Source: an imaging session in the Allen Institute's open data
# Drifting gratings set a column of mouse visual cortex beating five times a second

A grating gliding across a screen is a steady stimulus. The visual cortex of this mouse did not answer it steadily. On two of every three high-contrast trials, neurons from just below the surface to 400 µm deep rose and fell together four to five times a second. They kept roughly that pace whether the stripes passed once a second or fifteen times. On average, each beat peaked first in cells 200 µm down and about 18 ms later in the most superficial cells.

Beneath this rhythm, seeing added almost nothing to the column's total activity. Strong, fast gratings suppressed more cells than they excited and left the cortex quieter than a blank screen did. Yet the cells identified the direction of motion almost without error, even at 5% contrast.

## The circuit and the experiment

Primary visual cortex receives the eye's signals through the thalamus. Thalamic axons end most densely in layer 4, which drives layers 2 and 3 above it. Layer 5, below, sends much of the output to the rest of the brain. Inhibitory neurons restrain every stage, and the cortex projects back to the thalamus, closing a loop that can oscillate.

This four-month-old male mouse made the calcium indicator jGCaMP8s in neurons generally, so excitatory and inhibitory cells are mixed here and cannot be told apart. The indicator was tethered to ribosomes, which concentrates it in cell bodies. A two-photon microscope followed 2,391 neurons in eight planes, 50 to 400 µm deep, under a patch of cortex 400 µm wide. Each cell was seen 9.5 times a second. Because pairs of planes were visited in turn, the column as a whole was sampled 38 times a second, fast enough to resolve the rhythm. Activity is given as percentage change in fluorescence (ΔF/F).

For about an hour the head-fixed mouse watched 1,094 gratings, with no task. Each drifted in one of eight directions for two seconds, followed by one second of gray. One series varied contrast from 5% to 80% at a drift rate of 1 Hz. Another varied drift rate from 1 to 15 Hz at 80% contrast. Both series ran twice, before and after six minutes of gray screen, and 26 blank trials were mixed in. In all, 63% of cells were driven, meaning that a favourite grating from one half of the session excited them again in the other half. No running, pupil or eye measurements were available.

## A rhythm of the circuit's own

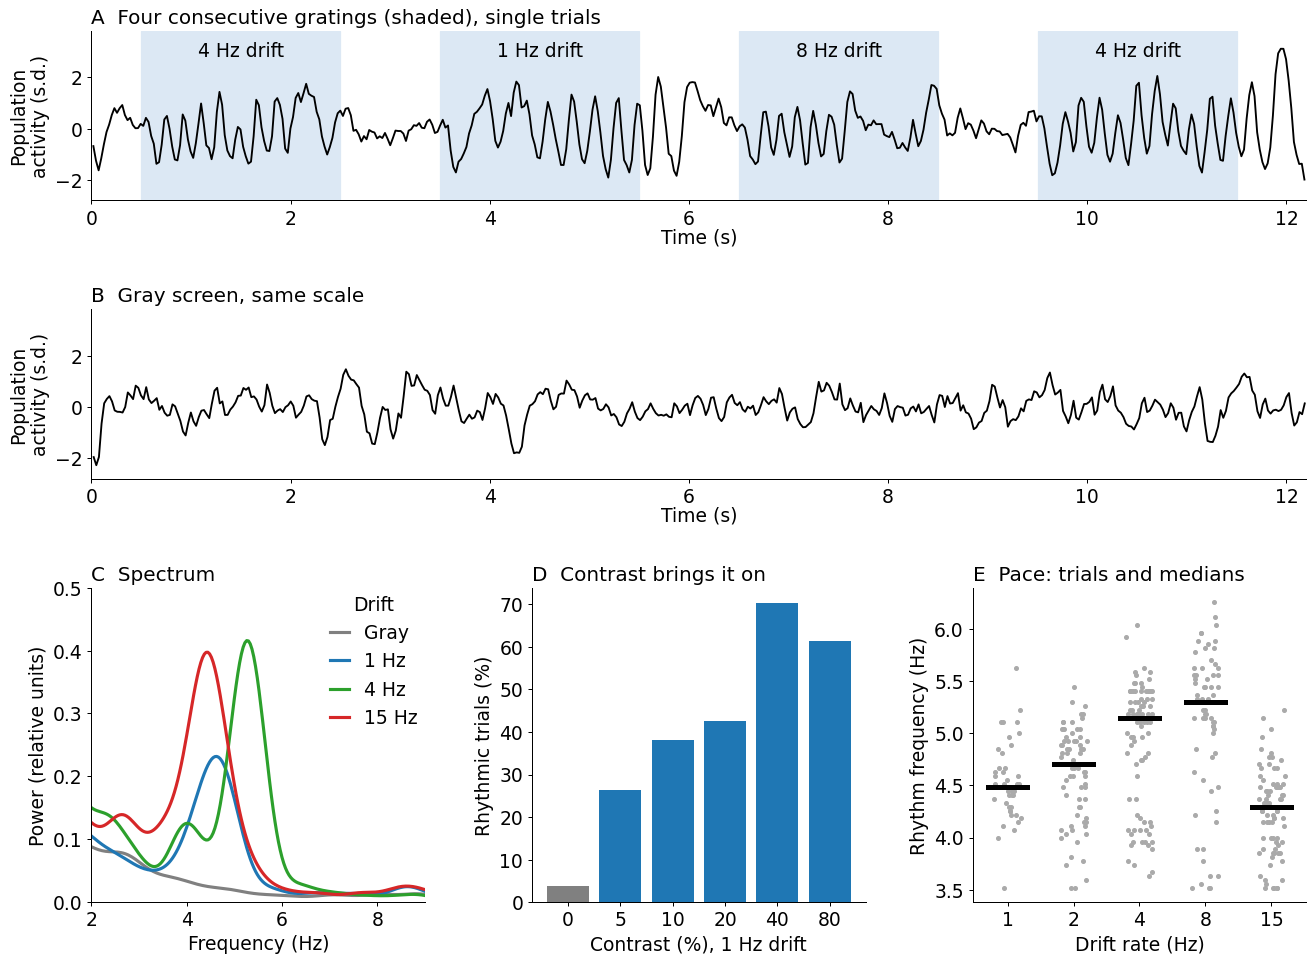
**Gratings switched on a rhythm whose pace they only weakly controlled.** The figure shows an especially clear stretch. A trial counts as rhythmic here if the population's 3.5–6.5 Hz fluctuation exceeded that of 95% of gray-screen periods. Of 765 gratings at 40% or 80% contrast, 66% were rhythmic, against one of the 26 blanks. Power in this band was six times its gray-screen level. With slow drift, the rhythmic share climbed from 26% at the lowest contrast, where there was no distinct peak, to 61–70% at the two highest.

The median frequency was 4.5, 4.7, 5.1, 5.3 and 4.3 Hz for drift at 1, 2, 4, 8 and 15 Hz. A fifteenfold change in the stimulus thus moved the rhythm by only about 1 Hz, and the rise to 8 Hz and fall at 15 Hz appeared in both halves of the session. At 4 Hz drift, however, a fifth of rhythmic trials ran at the stripes' own pace. Oblique gratings evoked the rhythm more often than horizontal and vertical ones (72% against 60%). Context may also matter: the same slow, high-contrast grating was rhythmic on 61% of trials among fainter gratings, but on 40% among faster ones.

Electrical recordings have described a similar rhythm. Senzai and colleagues (2019) found a 3–6 Hz oscillation in the visual cortex of awake, immobile mice, strongest in layer 4, and proposed it as a precursor of the primate alpha rhythm. Unlike the rhythm here, theirs was blocked by visual stimulation and often followed its end, so the two may not be identical. Nestvogel and McCormick (2022) tied such oscillations to the loop between thalamus and cortex. The likely mechanism is a cycle of inhibition and rebound in that loop, taking about 200 ms. Stronger input could shorten the silent part of the cycle, and 15 Hz stripes may slow it because the pathway follows them poorly. The thalamus was not recorded here, so both points are inference.

**Most cells took part, in nearly the same phase.** The signals of 99% of cells followed the beat of the other planes more closely than chance allows, and 96% of those peaked within an eighth of a cycle of it. No sizeable group peaked in the troughs, although the sample should include inhibitory neurons. Excitatory and inhibitory cells therefore probably lose and regain their drive together. This does not mean that each cell fired on each beat.

Such unanimity could come from brain movement or stray light, but the evidence favours neural activity. In well-driven cells, the oscillation was 2.2 times larger during their best gratings than during poor ones, while brightness rose only 1.1-fold. Movement or a flickering laser should scale with brightness. The background glow around the cells also beat, but even with all of it subtracted, 83% of cells still followed the beat in phase, and fewer than 1% opposed it. The rhythm behaves like a shared gate that chops up whatever response a cell is giving.

## The rhythm across depth

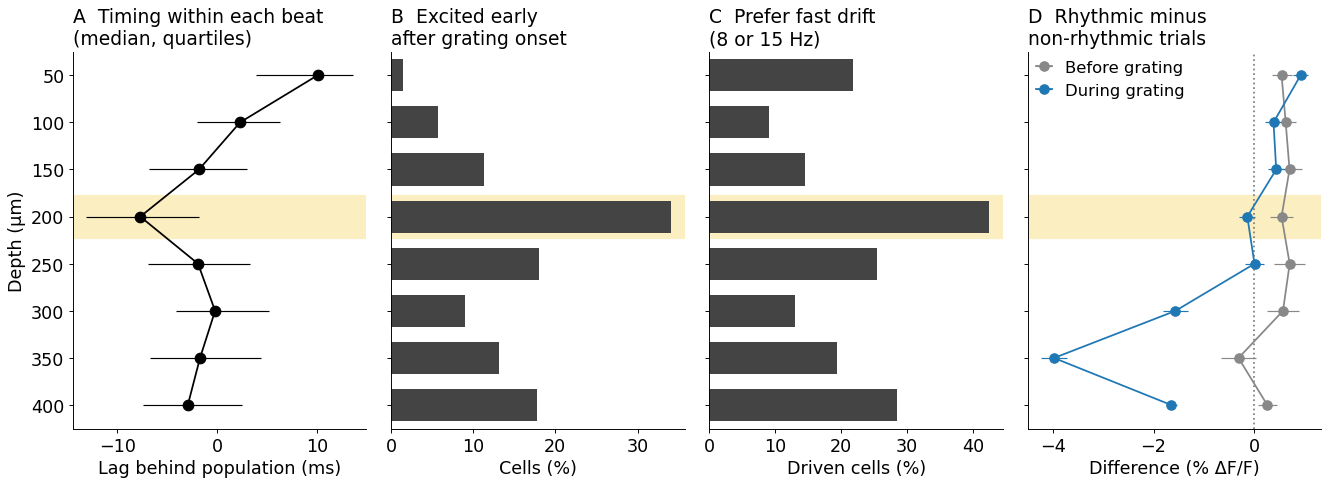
**Cells at 200 µm led the beat.** They peaked about 8 ms ahead of the population, while cells at 50 µm peaked 10 ms behind it. The planes between fell in order, and the deeper planes trailed the leaders by 4 to 8 ms. This profile repeated to within about 1 ms in the two halves of the session.

Two other properties singled out the same depth. At 200 µm, 35% of cells were excited within roughly 130 ms of the onset of a strong grating, compared with 12% elsewhere and 1% at 50 µm. And 43% of its driven cells preferred drift at 8 or 15 Hz, compared with 13% at 100–150 µm. Within the 200 µm plane, the more a cell favoured fast motion, the earlier it peaked in the beat (rank correlation 0.55). That relation was nearly as strong at 150 and 250 µm, but absent or reversed at 300–350 µm. Early and fast-preferring cells became more common again at 400 µm.

Early responses, a preference for speed and a leading phase are what direct thalamic input should produce. The simplest reading is that each beat enters at the thalamic input layer and spreads from there. Cell bodies were smallest at 250 µm (median diameter 12.7 µm) and largest at 350–400 µm (about 15 µm), which would fit layer 4 lying above layer 5. But 200 µm is shallow for layer 4, and these layer assignments are guesses. The sparse cells at 50 µm probably include the inhibitory neurons of layer 1, so their lag may reflect cell type as well as position. The lags are also lags of calcium signals. Cells whose signals decayed slowly tended to lag slightly more, so the numbers should not be read as synaptic delays.

**Deep cells lost activity when the rhythm ran, but the message survived.** For identical gratings, 71% of cells at 350–400 µm were less active on rhythmic trials, and 2% were more active. This loss, about 3% ΔF/F, appeared only once the grating began. It held when only nearby trials were compared, and remained in 52% of cells after full background subtraction. Cells at 50–150 µm showed no net loss. They were about 0.5% ΔF/F brighter on rhythmic trials, but were already so before the grating, which points to the animal's state. Measured from that starting level, 10% responded less and 11% more.

Strongly responsive cells gave 23% smaller responses to their favourite grating on rhythmic trials. This agrees with Einstein and colleagues (2017), who reported that 3–5 Hz oscillations reduce visual responsiveness. However, information about direction did not measurably suffer. Over a two-second grating, random sets of 100 cells identified the direction on 96% of trials, with or without the rhythm.

The rhythm also depended on something inside the animal. It could vanish for a while: in its weakest 100-second stretch, 3 of 33 trials were rhythmic where 16 would be expected. Activity just before a grating modestly predicted whether the rhythm would follow, ranking a rhythmic trial above a non-rhythmic one 66% of the time. Running or arousal is the obvious guess. Deep cells may need a continuous drive that each silent phase interrupts. Equally, an aroused state may both strengthen their responses and prevent the rhythm.

## Contrast changes which cells are active

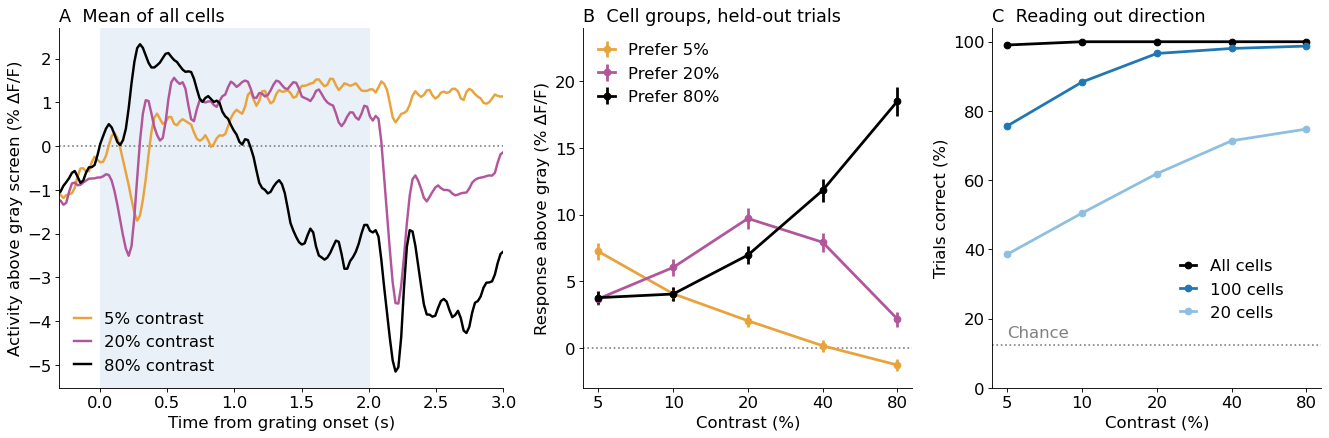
**A sixteenfold rise in contrast did not raise total activity.** Averaged over cells and over the grating, activity stayed between 0.5% and 1.0% ΔF/F above the gray-screen level for contrasts from 5% to 40%. Blank trials in the same series gave 0.9%. At 80% contrast it fell to 0.3% below gray. This flat average hid a reversal in time. Early in the grating, 80% contrast gave more activity than 5% (2.0% against 0.2%). In the last half second it gave less (−2.3% against 1.4%). The reversal occurred on trials with and without the rhythm.

Changes in blood flow can also dim fluorescence during gratings (Yogesh and colleagues, 2025) and may explain part of this late fall. But dimming should affect quiet and active cells alike, and the fall was at least five times larger in the most active fifth of cells than in the quietest.

The average also hid an exchange between cells. Across directions, 40% of cells were less active at 80% contrast than at 5%, and 19% were more active. Among cells driven in this series, 38% responded best at 20% contrast or below. In trials not used to find that preference, they gave about three times as much at their best contrast as at 80%. With only about seven repeats per half, the decline was individually significant in 20% of driven cells.

Millman and colleagues (2020) found that inhibitory VIP neurons favour low contrast, while somatostatin neurons, which inhibit pyramidal cells, favour high contrast. Inhibition that grows with contrast and builds over a second would explain both the reversal and the exchange, though adaptation of the input could contribute. One result differs from theirs. They found low-contrast pyramidal cells concentrated in layers 2 and 3, whereas here the low-contrast share was 33–42% at every depth. The mixed cell types, the indicator or this animal's state could account for the difference.

**Faint gratings were encoded almost perfectly.** Averaged over its two seconds, a 5% grating left the population's mean activity indistinguishable from a blank. Nevertheless, the pattern across cells gave the correct one of eight directions on 105 of 106 held-out trials, and on 1,093 of all 1,094 gratings. Chance is one in eight. With slow drift, random sets of 100 cells scored 76% at the lowest contrast and 99% at the highest. At 15 Hz they scored 85%.

Although different cells were most active at different contrasts, the code was largely shared. Direction patterns learned at 80% contrast identified 80% of the faintest gratings. A plausible explanation is that a cell's inputs fix its preferred direction, while inhibition sets the range of contrast over which it shows that preference. Whether the mouse itself perceived the faintest gratings is unknown.

## How a grating begins and ends

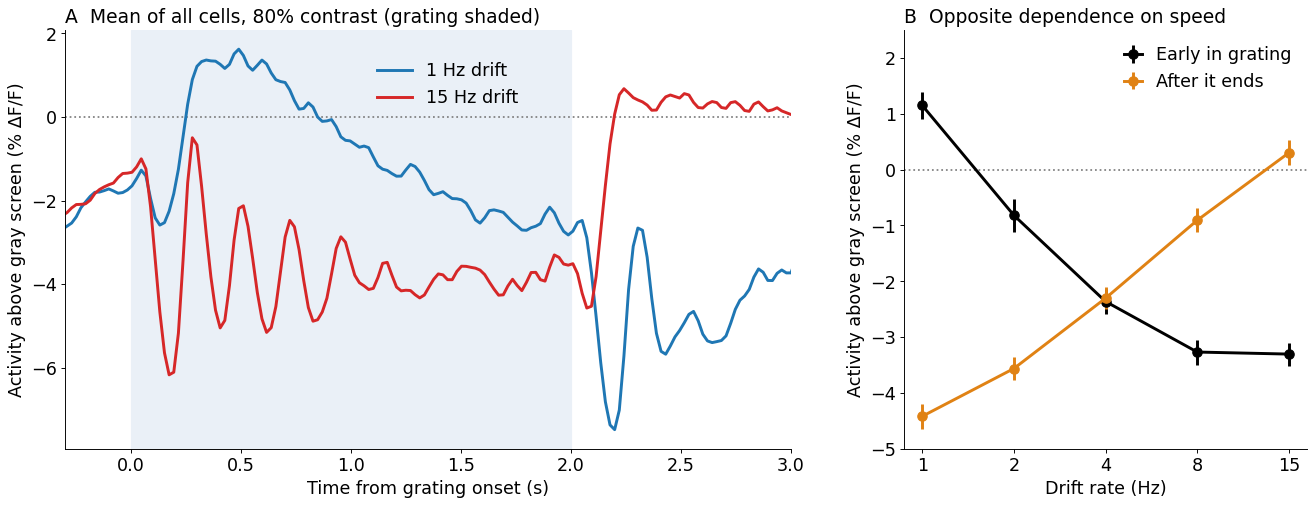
**The first large response to a fast grating was a fall in activity.** For drift at 4 Hz or faster, the brief excitation of the early cells gave way to a population-wide drop of about 4% ΔF/F, deepest at 170 ms. Activity dropped on 89% of these trials, against about half of blanks, as chance would give. In this dip 64% of cells fell and 9% rose. The rebound from it formed the rhythm's first full beat, timed so consistently that four or five cycles survive averaging over trials.

Slow, faint gratings caused a smaller and later dip, at about 280 ms for 5% contrast, 215 ms for 20% and 170 ms for 40%. The exception was the slow grating at full strength, where excitation largely hid or replaced it.

For many cells the suppression lasted. Averaged over all directions and speeds at 80% contrast, 29% of cells were reliably below both their blank-trial and gray-screen levels, and 17% were above both. Full background subtraction narrowed this to 24% against 18%, and the excess vanished when the brief, already subdued gaps between gratings served as the reference. Speed mattered greatly: the two groups were equal at 1 Hz (18% each), but stood at 41% against 10% at 15 Hz. With speeds pooled, the suppressed share grew from 13% at 50 µm to 33–43% at 250 µm and below. A cell suppressed on average could still be excited by its one favourite grating.

These cells evidently have considerable activity to lose when the screen is gray. The likely sequence is that a thalamic volley excites a minority of cells and recruits inhibition, which shuts down the ongoing firing of the rest. A pause in thalamic firing itself would look the same.

**Slow and fast gratings left opposite aftermaths.** By their last half second, both 1 Hz and 15 Hz gratings held the population below its gray-screen level. When a 15 Hz grating ended, activity returned to that level within 250 ms. When a 1 Hz grating ended, activity plunged by a further 5% ΔF/F within 200 ms, rang, and stayed low through the gap. Rhythmic power in the gap was 3.2 times the gray-screen level after 1 Hz, and 0.8 times after 15 Hz. Intermediate speeds fell in order between these extremes.

The same gray screen thus met two different cortical states. In the gap, 70% of cells were more active after the fastest grating than after the slowest, and 2% showed the reverse (37% and 3% with full background subtraction). After 15 Hz, 11% of cells overshot their resting level, including 23% of those at 50 µm. About 1% did so after 1 Hz.

Lingering indicator signal cannot explain this, because the gratings that excited cells most at first left the least activity behind. Fatigue of the responding cells is not enough either, since cells that the slow grating never excited were also low afterwards. One guess places the cause earlier in the pathway. Slow stripes dwell long enough to adapt each patch of retina, so their removal is itself a patterned stimulus that restarts the cycle of dip and rebound. Stripes at 15 Hz average to gray and leave no such imprint, so their end simply releases the cortex. Slowly fading inhibition within the cortex is another possibility.

## What remains open

This is one column in one mouse, and its thousands of cells are not independent tests of how mice in general behave. The largest gap is behaviour. Without running and pupil records, the rhythm's own effects cannot be separated from those of the state that permits it, and eye movements cannot be excluded as contributors at grating onset and offset. The focal planes drifted by 3 to 9 µm, but a readout of direction learned in the first half of the session was still more than 99% correct in the second.

The mouse's earlier experience of gratings is also unknown. That matters because Gao and colleagues (2021) found that 5 Hz oscillations become much more common once a stimulus is familiar. Within this hour, though, the rhythm grew rarer, from about 70% of high-contrast trials in the first half to under 60% in the second. It could be a mark of earlier experience, or simply how this animal's cortex handles strong input. In either case, a response averaged over two seconds concealed as many as ten cycles of shared firing and quiet.

